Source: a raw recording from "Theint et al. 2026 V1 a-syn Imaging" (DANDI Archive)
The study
Lewy body dementias involve alpha-synuclein aggregates in cortical neurons and impaired visual perception. Thy1-jRGECO1a mice received alpha-synuclein pre-formed fibrils, which seed aggregates, or a control solution in primary visual cortex (V1), and were imaged over the following months.

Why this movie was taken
It is one of many recordings, from several mice and months, made to compare neuronal activity. Awake head-fixed mouse 627, 3 months after injection, upper layers of V1; the file does not say which injection it received. jRGECO1a brightens when neurons and their processes fire; it does not report aggregates. Left: fluorescence. Right: same field, dF/F against each pixel's 30th percentile in the clip, black 0%, white +60%; faint flickering grain is photon noise. By protocol, gratings in one of 8 directions were shown to the opposite eye for 1 s, with 3 s gray between; onsets and directions are not in the file. The clip is 59.6 s (150 frames, each averaging 4 raw frames at 10 Hz, so 0.4 s), an excerpt of raw frames 291-890 of 1500. Pixels 1.1 µm. Rigidly aligned and smoothed; motion in depth and bleaching uncorrected.

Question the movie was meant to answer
Which cells or processes change in brightness during grating presentation, when, and how strongly?

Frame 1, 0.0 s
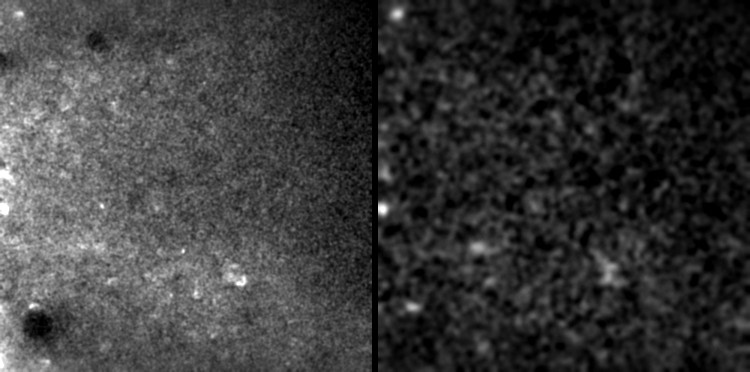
These are excitatory neurons in the upper layers of mouse V1. Under Thy1 they express jRGECO1a, a calcium sensor that brightens when spikes open voltage-gated calcium channels and calcium floods the soma and processes, then fades as calcium is cleared. In other Thy1-jRGECO1a mice, imaged under anesthesia, visual responses fell by half in only 0.11-0.18 s [PMC6181368], so a single burst can be mostly gone by the next 0.4 s frame. In healthy V1, a grating drives mainly neurons tuned to its orientation or direction, while local inhibition keeps most others quiet. Alpha-synuclein aggregates could disturb this by weakening synapses or altering excitability, and the recording asks how strongly and how reliably cells respond. One animal of unknown treatment cannot settle that.

At the start the network is mostly quiet. Diffuse fluorescence comes from densely packed dendrites and axons, with few distinct cell bodies; the round dark gaps are probably blood vessels, which lack sensor and absorb light. Only sparse sites exceed their own baseline: a small cluster of bright structures, perhaps a soma with adjoining processes, is modestly raised, as are a compact spot in the neuropil and a few near the field margin. The spot beside the largest vessel could equally reflect tissue movement. Without stimulus times I cannot call any of these visual responses.

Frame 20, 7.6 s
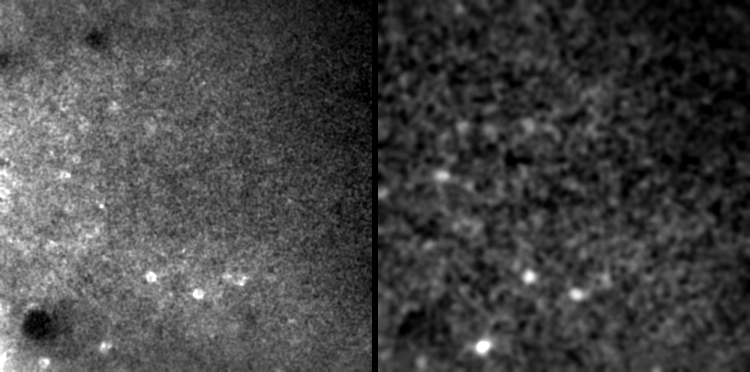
The network brightens together twice, 4 s apart, and individual neurons fire sparsely in between. The neuropil jumps about 11% above its usual level at 2.0 s and again at 6.0 s, then drops within 0.4-0.8 s. A distant soma in the upper neuropil, far from the largest vessel, rises by about 20-25% at 2.0 s and 6.4 s. That spacing equals the grating cycle, so shared visual drive is a natural explanation, though two repeats are few.

By 7.6 s at least four compact, soma-sized sites stand well above baseline: one about 50 µm from the persistently bright cluster, one about twice as far toward the largest vessel, one beyond that vessel and one across the neuropil. Their rounded, partly ring-like outlines suggest cell bodies with sensor excluded from the nucleus.

The soma between the cluster and the largest vessel also rose by nearly 40% at 1.2 s and was back at baseline by 2.0 s, as expected of a brief spike burst followed by calcium clearance. Its two events are 6.4 s apart, so at least one may be spontaneous or timed differently from a grating. The cluster's main soma stays bright but near its own baseline, probably from high resting sensor signal.

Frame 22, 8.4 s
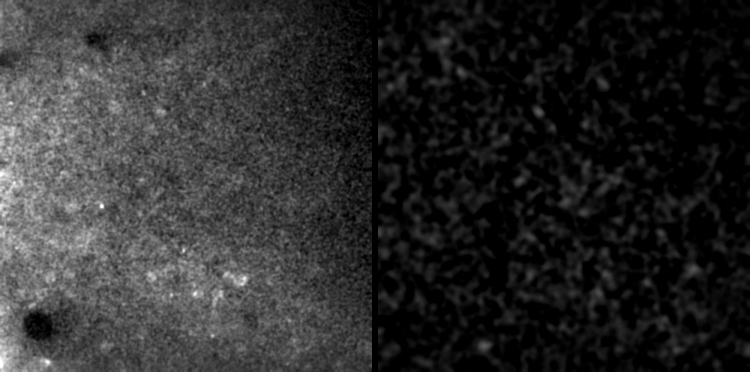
The neurons lit at 7.6 s fall silent at different times, and the shared neuropil signal then drops as well. By 8.0 s the soma between the persistent cluster and the largest vessel has fallen from about 41% to 27%, and the one nearer the cluster is almost at baseline, giving way to smaller puncta that are perhaps processes. The soma beyond the largest vessel stays high at about 65%, and a previously quiet, ring-shaped soma in the far neuropil brightens.

By 8.4 s nearly every site and most of the neuropil sit at or below baseline. Short tails remain: about 17% in the soma beyond the vessel, a similar trace in the far ring-shaped soma and 10% in the one between cluster and vessel. That is what clearance with a half-time of 0.1-0.2 s would leave after firing stops. The resting somata and puncta keep their outlines, so a general drop in firing and synaptic input explains the dip better than the tissue leaving focus. Its cause, whether inhibition, the end of shared drive or a change of brain state, is not visible here.

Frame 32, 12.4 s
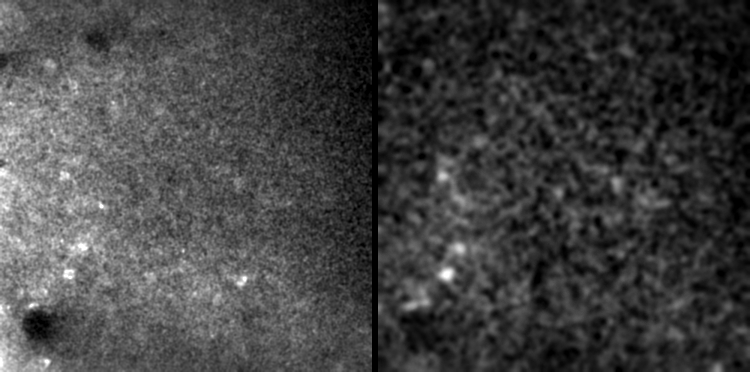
The neuropil brightens again at 10.0 s, 4 s after its last sharp rise, and neurons then fire in small, changing groups. Sites at the field margin brighten by 9.2 s. With the 10.0 s rise, a soma near the upper vessel reaches about 35%, and the distant soma follows at 10.4-10.8 s, as it did after the rise at 6.0 s. Three equally spaced neuropil rises, with one cell following two in a row, strengthen the case for grating drive.

A soma about 30 µm from the persistently bright one, on the side away from the largest vessel, peaks near 64% at 11.2 s and falls to about 20% by 11.6 s, a normal decline for calcium clearance. A soma midway between the vessels rises sharply at 11.6 s and is still about 27% above baseline at 12.4 s. That is longer than clearance alone would last, so it probably keeps spiking.

A site on the largest vessel's edge peaks at 12.0 s, and by 12.4 s two ring-like somata near that vessel are bright while much of the neuropil is mildly raised. They may share late input, since this comes about 2 s after the main rise.

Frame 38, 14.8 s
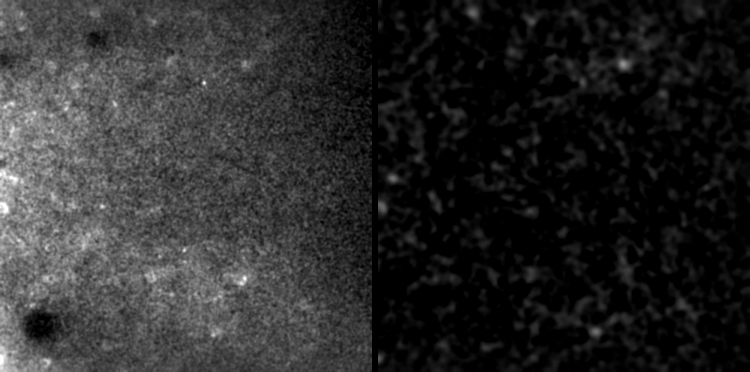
The strongest shared rise so far arrives at 14.0 s, again 4 s after the last, and several neurons fire with it. The neuropil climbs about 13% above its usual level, while the distant soma rises to about 50%, a ring-like soma near the upper vessel to nearly 40%, and two mid-field sites brighten. The distant soma holds through 14.4 s and is still about 30% above baseline at 14.8 s, outlasting the neuropil. It has now risen with or just after each shared rise at 2.0, 6.0, 10.0 and 14.0 s, which fits a grating response better than chance firing.

Before this, the soma midway between the vessels surges again to more than 50% at 12.8-13.2 s and has fallen to about 20% by 13.6 s, suggesting a second spike burst. The two somata near the largest vessel are at or near baseline by 12.8 s. That drop is steep but within what fast calcium clearance allows once firing stops.

By 14.8 s most tissue is below baseline. Resting structures keep their outlines, so the fall probably reflects the end of shared drive rather than movement.

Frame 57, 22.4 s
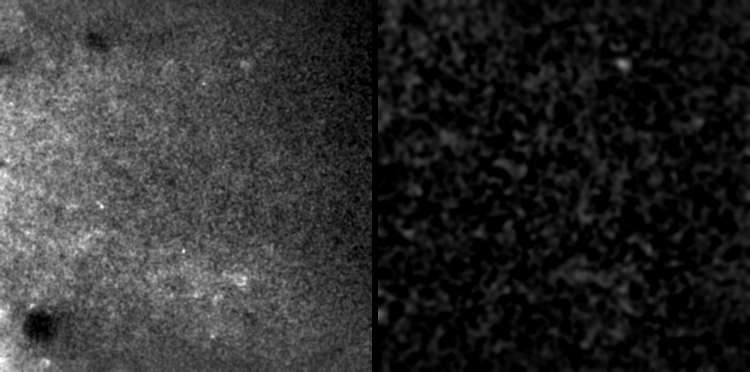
The network keeps its 4 s rhythm, with a weak rise at 18.0 s and a clearer one at 22.0 s, while individual neurons fire at other times. The distant soma joins both, by about 19% at 18.0 s and 42% at 22.0 s, so its response varies between cycles, as it would if gratings of different directions drove it unequally. Smaller neuropil rises near 16.0 and 20.0 s fall midway between the main ones and could be a later phase of the same response or spontaneous.

The soma between the largest vessel and the persistent one reaches about 54% at 15.6 s and fades over 0.8 s. A soma about 50 µm from the persistent one is weaker but raised at the same time. At 19.2 s the soma 30 µm from the persistent one fires again, together with one across the field. At 20.4 s a soma adjoining the persistent one briefly rises by 55% while the neuropil falls, so it fires independently of the shared signal.

After 18.0 s the neuropil drops below baseline at 18.4 s, but the persistent soma and puncta remain in place. Reduced input or a change in brain state is therefore more likely than a shift in depth.

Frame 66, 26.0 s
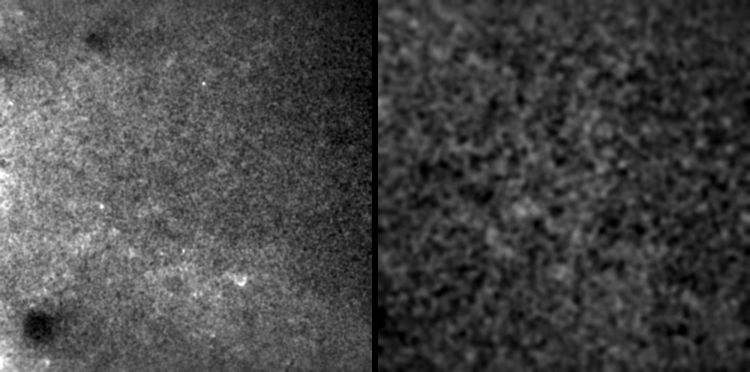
Individual neurons fire through a shared dip, and the neuropil then brightens as a whole at 26.0 s, 4 s after the rise at 22.0 s. The distant soma has returned near baseline by 23.2 s. A soma about 50 µm from the persistent one jumps by nearly 40% at 22.8 s and declines stepwise to about 20% at 24.0 s. This is several times slower than calcium clearance alone, so it probably keeps firing at a falling rate. A compact site at the margin climbs to the display ceiling by 24.0 s, as repeated firing would produce, although tissue shifting at the edge could mimic it.

By 24.8 s both have faded and nearly everything lies below baseline. The margin site was still bright at 24.4 s, so its loss is abrupt, but fast clearance allows it. The neuropil recovers from 25.2 s and peaks about 9% above its usual level at 26.0 s, with diffuse patches but few distinct somata. That pattern suggests dendrites and axons sharing input without many of the cell bodies in this plane firing strongly. The rise falls on the same 4 s grid as the earlier ones, so visual drive is the leading explanation.

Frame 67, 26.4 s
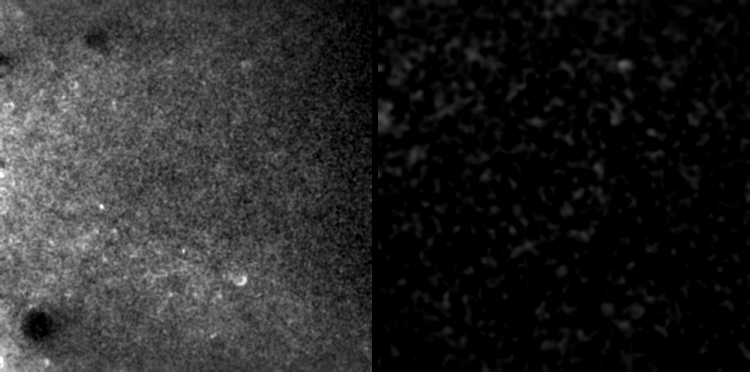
The shared brightening ends within one 0.4 s step, as fast clearance permits when synchronized input stops. At 26.0 s most of the neuropil was mildly raised; by 26.4 s nearly all of it is at or below baseline, including the diffuse patches between the vessels. With a half-time of 0.1-0.2 s in other mice of this kind, jRGECO1a need not leave much of a tail after so weak a rise. Each sharp rise on the 4 s grid has ended in a drop like this, so the brief neuropil signal may mark one moment of the grating cycle, with reduced drive or inhibition after it.

The persistent soma and nearby puncta stay where they were and keep their outlines, which argues against the tissue leaving focus, although a very small shift cannot be excluded.

The distant soma in the far upper neuropil stands about 20% above baseline against the general fall. It has been raised at this point in every earlier cycle, so a neuron responding to the same event slightly later than the neuropil explains it better than a chance entry into focus.

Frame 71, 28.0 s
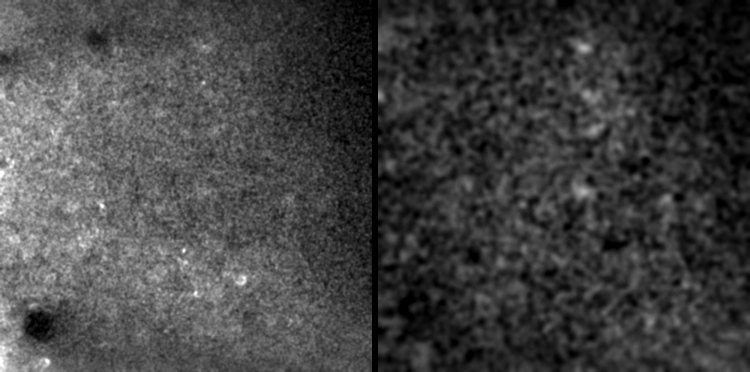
The network passes through a quiet phase after the 26.0 s rise and then brightens broadly again, out of step with the main 4 s rises. The neuropil sinks until almost nothing exceeds baseline at 27.2 s. The distant soma is already near baseline at 26.8 s, having fallen from about 23% in 0.4 s, an ordinary rate for calcium clearance from this sensor.

The neuropil recovers in two steps, at 27.6 and 28.0 s. A soma-sized site close to the soma between the largest vessel and the persistent one leads, already about 16% raised at 27.2 s, but by 28.0 s it no longer stands out. A different upper-field soma and several mid-field patches are then brightest, perhaps sharing synaptic input.

Broad rises about 2 s apart cannot both be onset responses to successive gratings. The 28.0 s rise lies midway between main rises, where weaker ones also occurred near 16.0 and 20.0 s, so it may be a late phase of the visual response or spontaneous network activity. Resting structures hold their outlines through the trough and recovery, so movement in depth is not needed to explain either.

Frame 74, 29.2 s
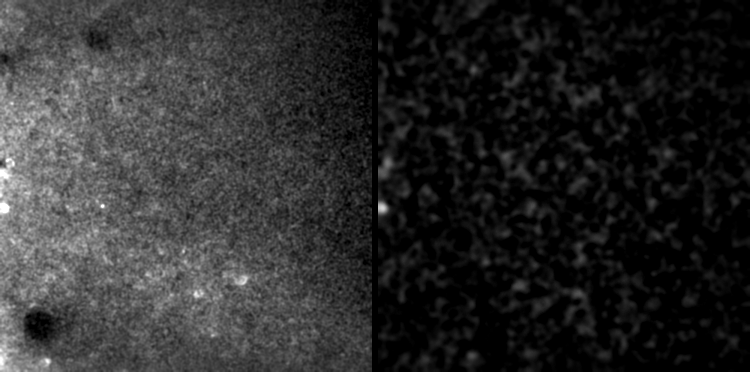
A group of neurons fires together at 28.8 s and falls quiet almost as quickly. The neuropil brightening of 28.0 s is mostly gone by 28.4 s, returns with several bright, compact sites at 28.8 s and is below its usual level at 29.2 s. The two strongest sites reach the display ceiling. One is a soma about 50 µm from the persistent one; the other lies about 15 µm from the soma between that region and the largest vessel, but is a separate cell.

Both leave tails, falling from nearly 50% above the surrounding neuropil to about 15% at 29.2 s, as expected when a short burst ends and calcium is cleared with a half-time near 0.2 s. A soma up-field of the largest vessel, also active at 19.2 s, brightens with them. Their coincidence suggests shared input. It comes 2.8 s after the main neuropil rise, however, so it could be a late visual response or spontaneous.

One margin site is up at 28.8 s and strengthens at 29.2 s against the general fall. It may be firing too, although edge displacement could mimic it.

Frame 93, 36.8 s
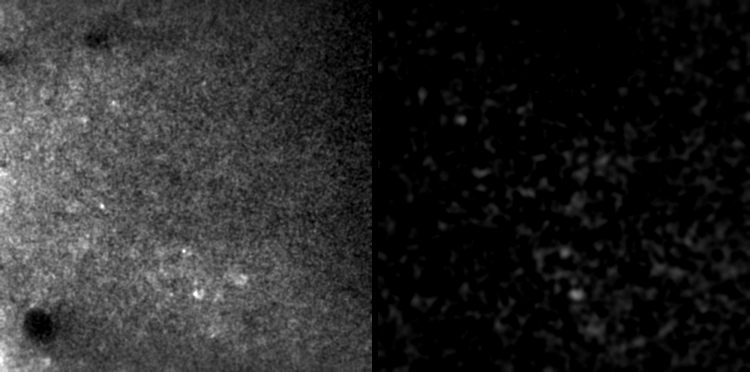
The distant soma and a mid-field partner fire strongly after a weak network rise at 30.0 s, and the 4 s rhythm then returns clearly at 34.0 s. At 30.4 s the distant soma is about 50% above its surroundings, and a soma up-field of the largest vessel about 40%, while most neuropil lies below baseline. Both keep roughly 30% at 30.8 s and are gone by 31.6 s, so they decay as firing cells do. The same two were raised together at 14.0 s, which suggests shared tuning, though this is a guess.

A margin soma flares at 31.2 s, and nearly everything falls below baseline at 32.8 s. At 34.0 s the neuropil rises about 7% above its usual level, with a soma near the upper vessel and the distant soma raised. A further soma up-field of the largest vessel rises at 34.8-35.2 s, and the neuropil brightens again more modestly at 35.6 s, with the soma midway between the vessels.

By 36.8 s the soma about 50 µm from the persistent one is raised by 25% in quiet neuropil, which points to its own firing. The smaller rises near 31.6 and 35.6 s fall between the main ones.

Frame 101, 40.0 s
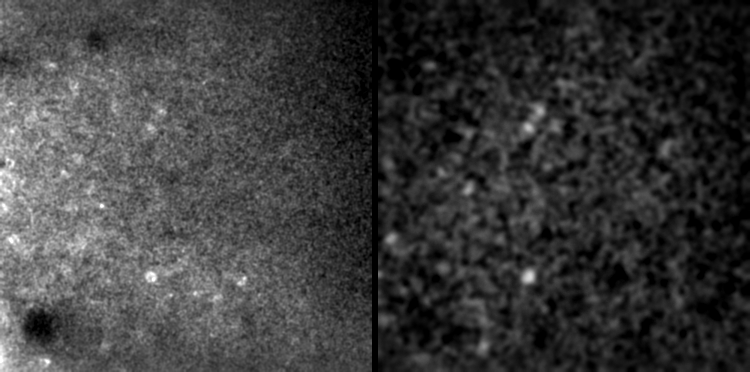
One expected network rise nearly fails, a deep trough follows, and a few somata then brighten ahead of the neuropil. The neuropil peaks at 37.6 s and is already falling at 38.0 s, when the 4 s grid predicts its rise; the distant soma gains only about 10%. Responses in this cycle are therefore weak, perhaps because the grating suited these cells poorly or the animal's state changed. By 38.8 s the tissue is almost wholly below baseline, with the persistent soma still in place, so reduced network input is plausible.

The soma about 50 µm from the persistent one holds its signal through 37.2 s and fades to baseline by 38.0 s, as firing followed by clearance would.

By 39.6 s two neighbouring somata in the upper mid-field brighten. The upper one dims by 40.0 s as the neuropil rises and its partner strengthens, an opposition that favours separate firing. The soma between the largest vessel and the persistent one then peaks at about 42%; it is the cell active at 1.2, 7.6 and 15.6 s. The 40.0 s neuropil rise comes midway between main rises, like those at 16.0, 20.0 and 28.0 s.

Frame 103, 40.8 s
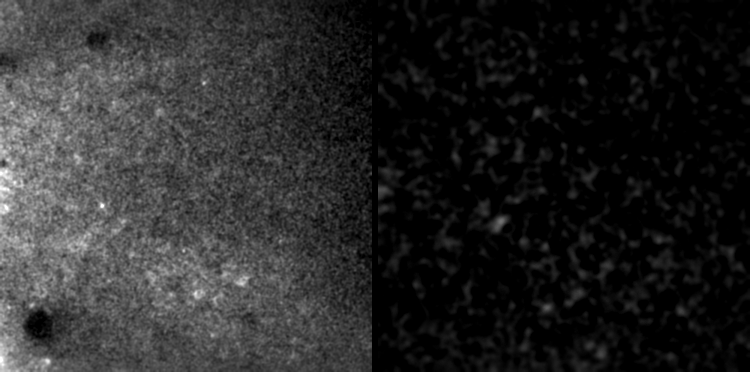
The mid-cycle activity of 40.0 s dies away, and the active neurons lose their signal at the pace of calcium clearance. By 40.4 s most neuropil is at or below baseline, and it stays low at 40.8 s. The soma between the largest vessel and the persistent one falls from about 42% to 23% and then to baseline, a stepwise decline that fits a burst ending with perhaps a few later spikes. The persistent soma and the other resting outlines stay in place, so nothing requires the tissue to have left focus.

An oblique, process-like streak up-field of that soma appears at 40.8 s, raised by about 24%. The same site brightened at 16.8 s, so it is probably a dendrite or small soma that fires on its own.

Of the two upper mid-field somata, one keeps a trace of about 15% through 40.8 s, while its partner has almost gone within 0.4 s of 40.0 s. Both speeds are possible for this sensor, and their different courses still favour separate firing.

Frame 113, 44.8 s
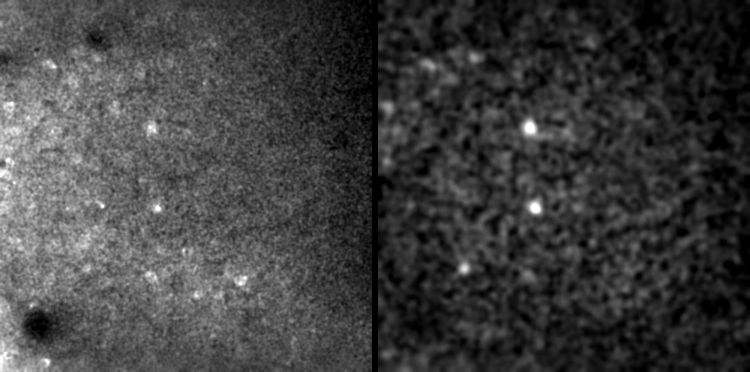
The network gives another rise on the 4 s grid, and one neuron then produces one of the clip's clearest firing events. The neuropil climbs through 41.6 s to a peak at 42.0 s, almost without distinct somata, and is dark by 42.8 s. Even the distant soma stays near baseline, so the shared signal here comes mainly from dendrites and axons.

The soma between the largest vessel and the persistent one starts to rise at 43.2 s and reaches the display ceiling at 43.6 s, about 65% above its surroundings, while almost all the neuropil is at or below baseline. It falls to about 40% at 44.0 s and 17% at 44.8 s, with its resting ring still visible and the neuropil rising. A decline over 1.2 s is slower than this sensor's usual clearance, so spiking probably tapers off rather than stopping at once. It is the cell active at 40.0 s.

By 44.8 s two mid-field somata and a smaller site are bright. The upper soma was already weakly raised at 43.2-43.6 s and the smaller site at 44.4 s, so they do not start together; partly shared drive, perhaps visual, remains possible.

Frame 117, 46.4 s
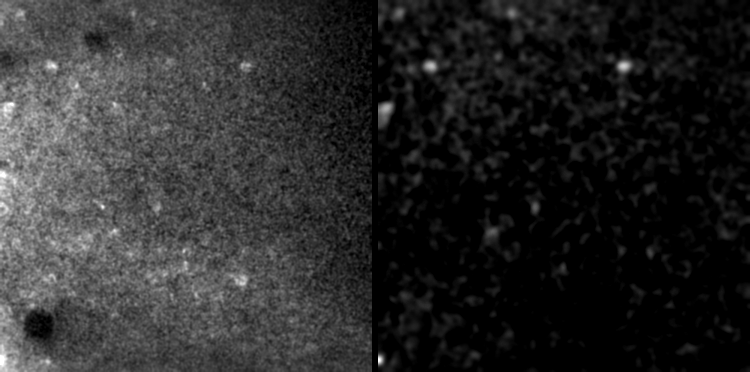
The lower mid-field soma keeps firing at a falling rate, and the network's next 4 s rise at 46.0 s then recruits other cells. The lower soma dims from about 55% at 44.8 s through 37% to a 19% trace at 46.4 s, with its outline still visible. It does so while the neuropil falls, recovers and falls again. Clearance alone would end much sooner, so tapering spikes are the better explanation. Its upper partner fades faster, nearly gone by 45.6 s, and a soma between them brightens briefly at 45.2 s. The smaller site disappears within 0.4 s, which fast clearance also allows.

At 46.0 s the neuropil peaks about 7% above its usual level, on the grid followed since 2.0 s. The distant soma rises with it and reaches about 42% at 46.4 s, when most neuropil has dropped below baseline, and a soma near the upper vessel and a margin site are raised too. The distant cell has now accompanied most of the main rises, missing or nearly missing only those at 38.0 and 42.0 s, so it is the best candidate for a grating-driven neuron.

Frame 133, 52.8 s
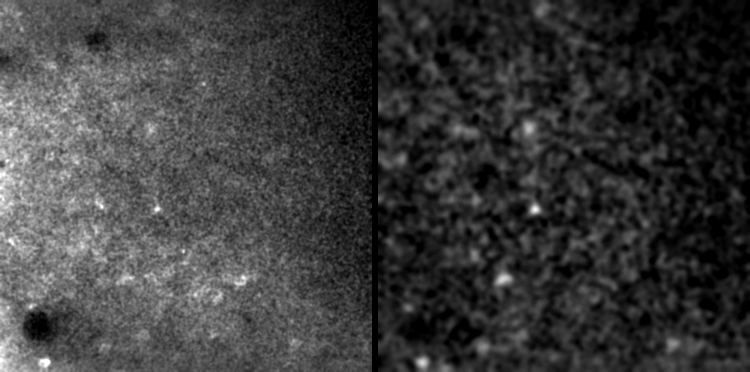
One neuron fires for seconds while the network around it rises and falls. The soma near the upper vessel stays raised after 46.4 s, dips at 47.2 s, climbs to about 50-60% at 47.6-48.0 s and is still high at 48.8 s. At 47.6 s almost all the neuropil is below baseline, and by 49.6 s the cell has faded while the neuropil is rising, so it varies independently. Because jRGECO1a clears so quickly, this implies renewed or sustained spiking. The distant soma is at baseline by 47.2 s.

Puncta near the persistent soma at 48.4 s are probably processes, and an elongated site on its other side at 50.8 s includes the soma that fired at 11.2 s. The neuropil rises weakly at 50.0 s, on the 4 s grid, and the distant soma by about 20%. At 51.2-51.6 s the tissue reaches its deepest trough. Resting structures remain recognisable, so reduced input probably contributes, while a slow 6% loss of fluorescence across the recording, perhaps bleaching, deepens late troughs.

By 52.4-52.8 s the neuropil recovers and several compact sites are bright, including both mid-field somata of 44.8 s.

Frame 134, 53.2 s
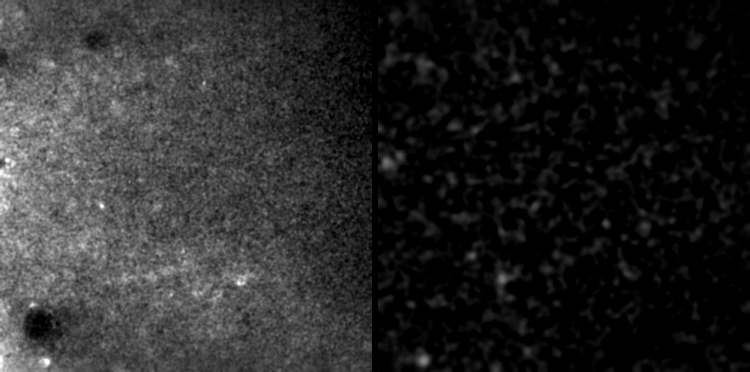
The neurons bright at 52.8 s lose their signal at different rates, as cells do when each stops firing and clears its own calcium. Most of the neuropil drops to or below its usual level within 0.4 s. The small mid-field site is the lower soma that fired at 44.8 s; it was raised through 52.0-52.8 s and falls from about 38% to 10%, a drop that fast clearance allows.

A site between the largest vessel and the persistent soma falls from about 37% to 21%, a fading tail. It lies about 30 µm from the cell that peaked at 43.6 s, so a different neuron fired here. A faint streak beside it may be one of its processes. The margin site below the largest vessel holds almost steady at about 25%, which suggests continued firing, although edge displacement remains possible.

The persistent soma and the other resting outlines stay recognisable, so the shared drop is better explained by the end of a common input than by a shift of the imaging plane. It comes between main rises of the 4 s cycle.

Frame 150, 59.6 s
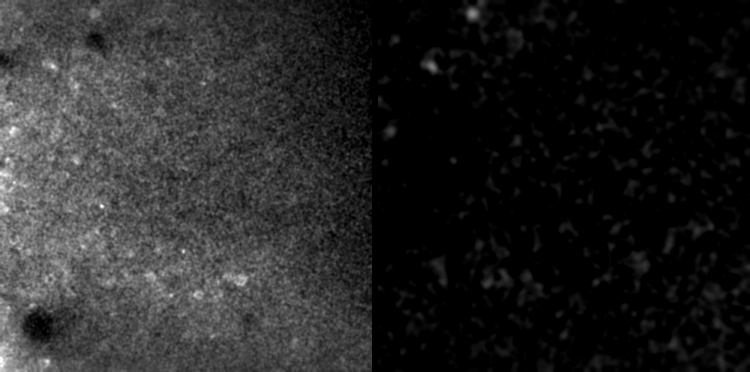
Neurons fire singly and in small groups to the end, with two more network rises on the 4 s grid. A weak one comes at 54.0 s, when the distant soma gains about 20%, and a clear one at 58.0 s. The soma about 30 µm from the persistent one, on the side away from the largest vessel, starts to brighten at 55.2 s in quiet neuropil, peaks near 70% at 55.6 s and is almost at baseline by 56.4 s, one of the strongest firing events.

At 56.4 s five compact sites light up although the neuropil is lower than just before or after, which favours firing; they have faded by 57.6 s. At 58.8 s three somata brighten together by more than 40%: two neighbours up-field of the largest vessel and the one about 50 µm from the persistent cell. All fade markedly by 59.2 s. The soma beside the upper vessel ends weakly raised.

The neuropil has peaked at 14 of fifteen 4 s marks, and the distant soma has risen at about twelve of them. Gratings therefore probably drive both, although without onset times the delay, direction and any effect of alpha-synuclein cannot be read.

